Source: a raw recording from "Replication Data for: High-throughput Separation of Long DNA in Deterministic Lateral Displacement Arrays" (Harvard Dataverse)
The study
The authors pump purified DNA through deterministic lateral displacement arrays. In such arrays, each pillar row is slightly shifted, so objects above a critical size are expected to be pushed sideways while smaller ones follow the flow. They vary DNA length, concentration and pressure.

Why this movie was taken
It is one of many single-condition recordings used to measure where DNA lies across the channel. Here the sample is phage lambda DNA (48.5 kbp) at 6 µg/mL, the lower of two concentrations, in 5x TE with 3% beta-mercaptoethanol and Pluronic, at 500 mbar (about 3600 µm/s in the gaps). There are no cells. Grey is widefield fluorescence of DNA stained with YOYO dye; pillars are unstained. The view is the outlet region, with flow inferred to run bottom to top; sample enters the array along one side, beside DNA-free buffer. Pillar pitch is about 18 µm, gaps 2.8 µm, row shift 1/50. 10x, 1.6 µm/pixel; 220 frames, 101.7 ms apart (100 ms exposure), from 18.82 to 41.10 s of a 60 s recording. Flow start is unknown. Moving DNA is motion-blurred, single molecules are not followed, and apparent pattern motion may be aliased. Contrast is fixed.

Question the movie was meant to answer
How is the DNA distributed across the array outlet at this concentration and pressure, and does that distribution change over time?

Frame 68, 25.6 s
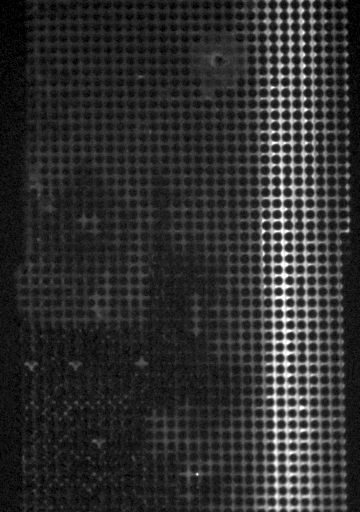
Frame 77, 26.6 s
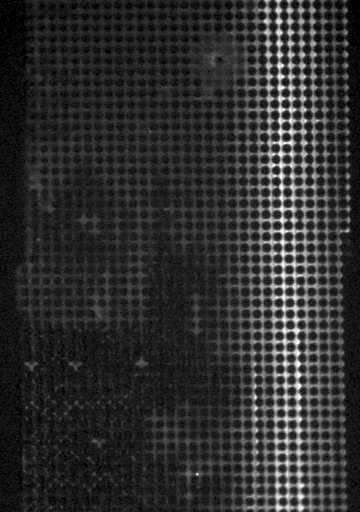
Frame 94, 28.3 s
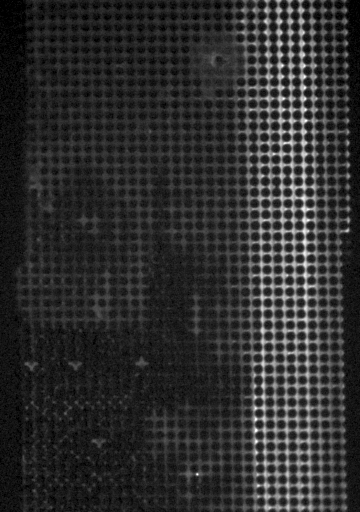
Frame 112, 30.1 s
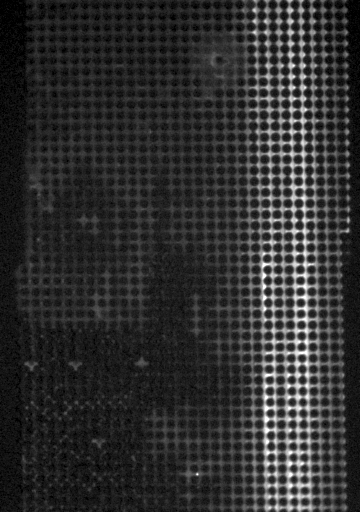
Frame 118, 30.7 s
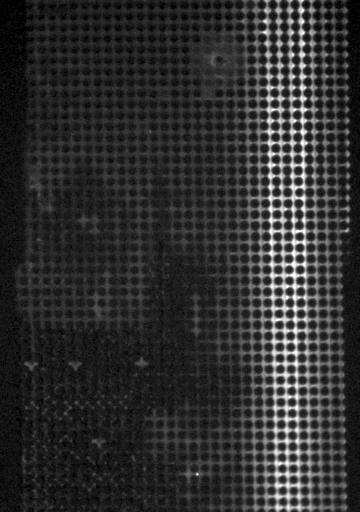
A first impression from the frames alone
DNA forms a thread narrower than a lane, detached from the core by two or three dimmer lanes. At 24.5 s and 31.3 s a thin beaded line runs along the pillars beyond a dim gap, so the profile at the buffer side is not monotonic; at 31.3 s the thread is also broken by a gap several rows long. A simple diffusing or shifting sample-buffer boundary should give a graded edge, not an outer thread. Inference: folded sample layers, DNA gathered onto a separating streamline by elastic stress, or intermittent ejection from the core upstream.

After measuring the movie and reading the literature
Some DNA threads keep their lane, leakily
In a microscopic pillar maze meant to sort DNA by size, short-lived bright threads of DNA appear at the edge of the stream against one side of the pillars, and some of them (4 of 10 measured) keep to one tilted pillar lane farther than liquid there should, while gradually losing DNA to the next lane.

Not tested, and decisive: an inert dye beside the DNA, and exposures short enough to see molecules. What follows concerns where threads go, not what holds them.

A deterministic lateral displacement array sorts by whether an object follows the liquid. Liquid crosses from one tilted pillar lane to the next about every 50 rows; large objects are held by the pillars and keep their lane. This recording of dilute lambda DNA at 500 mbar was taken to see where DNA leaves on average.

The first reader's thin bead line is there. In frame 57 its beads (224) match the core (220-241), with two lanes near 100 between; in frame 124 it is broken. Summed over the lane the contrast nearly vanishes, so it is narrow rather than full. It occurs beside the band in 28 of 220 frames, and in two of four other movies.

Bulk fluctuations move with the liquid: they slip 8 px across lanes over 320 px, where 6.5 is expected. Threads lie on the pillar side of their lane in 10 of 10 outer events. In four of four fits their offset is flat. Because the measuring window could force flatness, I painted synthetic threads and measured them identically: passive ones give -0.008 to -0.019, displaced ones zero. Four of ten events stay 33-38 rows in their lane, beyond what passive flow permits from that position.

The rest goes the other way. Five of ten leave by 22 rows, as passive fluid may; one is ambiguous. The four persistent threads keep only 10-33% of their signal. Tails drift across, pieces jump at recurring rows, and three fits in the dilute 200 mbar movie are mixed.

I conclude that some threads, in this movie, are DNA in leaky displacement mode (about 60%), while a folded or pulsing sample layer remains a serious rival (30%). Elastic gathering has no direct support.

Could the recording have made it? The view is a flat projection through the depth, so depth-dependent flow could blur passive and displaced paths; a 100 ms exposure smears about 80 px, inflating length; mild smoothing, gamma and saturation affect brightness, not the moving front. The 22 s excerpt limits the count to ten. Averages cannot produce it, since it is in single frames.

Nearest known is the source paper, PMC9611613, which discusses displacement and super-molecules but shows this condition as averages. PMC10893274 attributes stripes at 400 ug/mL to inlet concentration fluctuations and focusing. What is left is a time-resolved case of a known kind.

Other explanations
Passive folded or fluctuating sample-buffer layer (30%). For: 5 of 10 events end as early as passive flow allows, tails drift across, the left edge as a whole fluctuates, front speed matches the estimated mean pore speed, and a partly filled lane fills on its pillar side anyway. Against: flat slopes in 4 of 4 main-movie fits and 33-38 rows in 4 of 10 events; but the passive model is mine (2D, parabolic gap, no diffusion or local defects).

Large aggregates, concatemers or entangled groups (an identity for the displaced DNA, perhaps 25%; overlaps with the best explanation). For: isolated bright streaks far from the band. Against: threads shed DNA gradually; lambda DNA was heated to remove concatemers. Not resolvable at 100 ms.

Elastic gathering onto a separating streamline (7%). For: high Deborah number. Against: dilute sample, C/C* about 0.065; no stress or velocity map; few threads at 1000 mbar, though at another concentration.

Imaging artefact (3%). Against: the front crosses the field in successive frames. Local defects: endings recur near y=350-365 in lane 233 and near 80 in lane 244, so pillar or debris irregularities probably shape where threads jump.

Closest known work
Nearest opened: PMC9611613 (source, opened in parts). Same device, DNA and displacement/zigzag ideas, including partial displacement and postulated super-molecules. Left as new: time-resolved outer threads in a dilute lambda stream, with lane-keeping measured for 4 of 10.
PMC10893274 (opened at keyword passages): lambda DNA at 400 ug/mL; vertical stripes attributed to sample concentration fluctuations plus viscoelastic focusing in the inlet channels. This could also explain threads here. Differs: semidilute, other arrays, no lane-keeping test.
PMC10603618 (opened at keyword passages): high-concentration DNA waves with local flow direction differing from bulk. Differs: concentration, mechanism.
PMC13118485, PMC6630740 (abstracts only): DLD of bead clusters and of red cells.

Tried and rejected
Withdrawn: that all threads keep their lane; that passive fluid must leave 'within a few rows'; the -0.0204 expectation; and the one-sidedness as evidence (the other side has few dim lanes before the wall, so it is barely testable).
Weak tests: the 'gap row' mask in a check took 270 of 445 rows, so its offsets mix gap and junction, and comparison with a strict gap model is not valid; a check paints both. In the core, 7 of 8 events stay 25 rows or more, which sits uneasily with bulk zigzag and may reflect overlapping fluctuations. The lane-following result in the 117 ug/mL movie (dx 0) may be dominated by its own threads. Bulk centroid slope (0.003-0.008) was ambiguous because of wall steps. Concentration inside beads relative to the core cannot be told at this resolution.

